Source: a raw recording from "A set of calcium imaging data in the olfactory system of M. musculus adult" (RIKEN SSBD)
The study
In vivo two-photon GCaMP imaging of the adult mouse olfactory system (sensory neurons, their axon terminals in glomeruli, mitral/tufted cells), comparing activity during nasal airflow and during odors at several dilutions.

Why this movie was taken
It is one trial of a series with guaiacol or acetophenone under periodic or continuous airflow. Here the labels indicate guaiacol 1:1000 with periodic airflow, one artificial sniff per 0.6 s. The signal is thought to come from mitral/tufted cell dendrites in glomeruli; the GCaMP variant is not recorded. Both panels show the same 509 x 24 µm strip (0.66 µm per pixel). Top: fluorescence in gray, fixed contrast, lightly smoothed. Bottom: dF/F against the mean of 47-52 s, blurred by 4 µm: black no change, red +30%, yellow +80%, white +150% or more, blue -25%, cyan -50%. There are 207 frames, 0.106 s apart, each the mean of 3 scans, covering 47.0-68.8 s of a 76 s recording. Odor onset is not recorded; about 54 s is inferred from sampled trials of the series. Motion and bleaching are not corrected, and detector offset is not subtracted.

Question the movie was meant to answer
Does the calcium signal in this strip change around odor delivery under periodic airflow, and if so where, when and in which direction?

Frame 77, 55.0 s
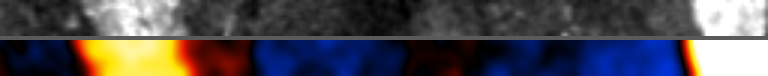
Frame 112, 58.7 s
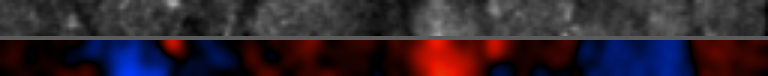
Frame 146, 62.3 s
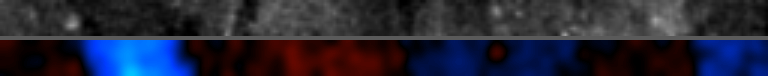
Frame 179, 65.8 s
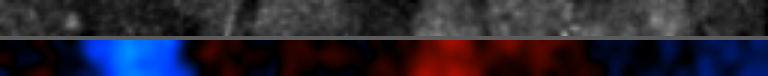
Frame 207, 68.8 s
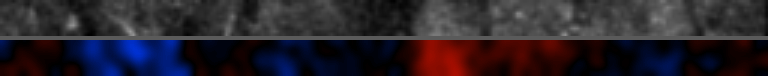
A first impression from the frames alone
Mid-strip tufts may respond more strongly to plain airflow after guaiacol than before it. The glomerulus that hardly adapted to odor peaks at about +26% late in the movie, against about +12 to +15% in its ordinary pre-odor cycle. The difference shows in frames from 66.3 to 68.2 s, which fall at a similar part of the sniff as the pre-odor frames from 50.1 to 54.4 s. The 60 µm domain has lost much of its airflow swing over the same period, so one odor episode seems to leave opposite after-effects in different glomeruli. Lingering odorant, release from inhibition normally supplied by the silenced glomerulus, and short-term facilitation are all possible. One pre-odor cycle near 53.1 s already has a hot core, so slow drift or cycle-to-cycle variation is a serious alternative.

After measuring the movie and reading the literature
One glomerulus answers air more after guaiacol
In both usable recordings from one mouse preparation, one small olfactory-bulb domain swings 13-20% more with each air puff after guaiacol than before, while the adjacent domain does not change; whether leftover odor causes this was not tested.

The decisive tests, odor-free trials and a record of odor clearance, cannot be run here. What follows is therefore a measured after-effect with an untested cause.

Before odor, mitral/tufted domains in this strip follow each artificial sniff. After guaiacol, one mid-strip lobe, midA, follows the air pulses with a larger swing: +13% [9, 18] in this movie and +20% [15, 24] in the only comparable trial. In 19 of 22 post-odor cycles the swing exceeds the largest pre-odor swing. The adjacent lobe, midB, changes by +1% and +2%, with intervals spanning zero. Splitting the pre-odor period in half gives no such gain in any of four periodic-airflow trials (-5.5 to +0.1%). The image does not shift, and the gray panel agrees, at about +15% for midA and +1% for midB. The first reader's larger difference partly reflects sniff phase, and 'mid-strip domains' should read 'one lobe'.

The same episode leaves the 60 µm domain 75-81% weaker. Opposite after-effects are thus seen in two of two guaiacol trials of one preparation. Acetophenone and continuous-airflow movies cannot test it, because the lobes are silent or unpulsed.

The cause is open. Leftover guaiacol or persistent odor-evoked activity is the plainest reading: midA is driven harder by guaiacol than midB, and needs only about 7% of the odor-evoked extra peak. But several measurements go against it. A uniform residue predicts equal fractions in the two lobes, while midB shows only 1.6-2.9%; the gain does not fade; and the peak lacks the phase advance seen during odor. The match between the odor profile and the after-effect is mainly a two-lobe contrast, disappearing over the whole strip. Facilitation within midA is almost as likely, though other odor-driven domains lose swing. Release from inhibition by the 60 µm domain fits poorly: that domain recovers while midA stays high or grows, and the correlation is not significant and of the wrong sign. Drift contributes something: several domains brighten by 2-3.5%, and midA's mean rises 1.5-2.2% under continuous airflow too.

A separate lead: left-edge swing rises by 71-78% after acetophenone, but that domain is near antiphase to the mid lobes, so lost contaminating light could mimic it.

The probable source paper (Iwata et al. 2017, inferred) could not be read. The nearest opened paper, PMC13066794, shows post-odor activity for seconds in mouse glomeruli, with inverted ON and OFF patterns. An increased air-pulse response was not found in a limited search.

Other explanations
1. Use-dependent facilitation or post-odor gain in midA (about 30%). FOR: near-proportional scaling within midA, no decay, no phase advance. AGAINST: other strongly odor-driven domains (60 µm, right edge) lose swing; no test with another odor possible.

2. Release from inhibition by the silenced 60 µm domain (about 10%). FOR: they coincide; after acetophenone, with several domains silent, left-edge swing rises +78% [56, 101] and +71% [49, 97], with 10/11 cycles above pre maximum in both, though that domain is near antiphase to the mid lobes, so lost contaminating light could mimic it. AGAINST: the 60 µm mean recovers (-0.285 to -0.174; -0.255 to -0.175) while midA stays high or grows; Spearman +0.32 (p=0.34) and +0.49 (p=0.13), not significant and of the wrong sign; midB unchanged.

3. Drift, focus, brightness or cycle variation (about 12%). FOR: mean rises in several domains; midA mean also rises 1.5-2.2% at 65-68.8 s in continuous flow; scaling by brightness within midA; no odor-free trial. AGAINST: pre-odor null -5.5 to +0.1%, midB flat, replicate, stable image.

4. Stronger air pulses after the odor valve closes (about 8%). FOR: air flow was not recorded. AGAINST: midB unchanged and the 60-82 domain falls by 20-21%.

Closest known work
Nearest: PMC13066794 (opened in passages). Mouse mitral/tufted glomeruli show odor-specific activity for seconds after odor offset. Same: post-odor change in dendrites imaged in glomeruli. Differs: there ON and OFF patterns are anticorrelated; here midA is odor-excited and afterwards has larger sniff-locked peaks. What is left as new: a rise in the air-pulse response of one lobe beside an unchanged lobe and a silenced domain, in one preparation.

PMC4585128 (opened in passages): after 30 s of odor, glomerular odor responses fall, attributed to sensory-neuron adaptation. Like the 60 µm domain's loss; opposite sign to midA; tests odor, not air.

PMC5719977 (opened in passages): mitral cells adapt to continuous background odor; no matching after-effect on air in the passages returned.

PMC3027679 (not opened, abstract opening only): nasal flow rate reshapes bulbar odor response in rat; relevant to the flow rival.

Iwata 2017 Neuron: not readable here.

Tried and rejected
- Sniff-rate change: same 0.598 s period.
- Image shift: 0 to 0.1 px pre to post. Per-second shift estimates failed in trial 31 (SD of tens of pixels) and were not used.
- Repeated frames and saturation: none of note.
- Whole-mid-strip brightness change: midB swing unchanged.
- Pre-odor split as null: no gain in any of 4 periodic trials.
- Odor-profile match as evidence for residual odor: weakened, since it reflects mainly a two-lobe contrast and vanishes over the whole strip.
- Depth of 60 µm silencing, the reader's proposed test: not significant, wrong sign for disinhibition.
- Raw gray between trials: not used; near-equal saturated fractions suggest per-movie contrast.
- Continuous airflow as a test of residual odor: uninformative; both lobes drift by up to 2-3%.
- My earlier statement that every post-odor peak reached the pre maximum was too strong: 19 of 22 exceed it.
- One script failed on syntax.

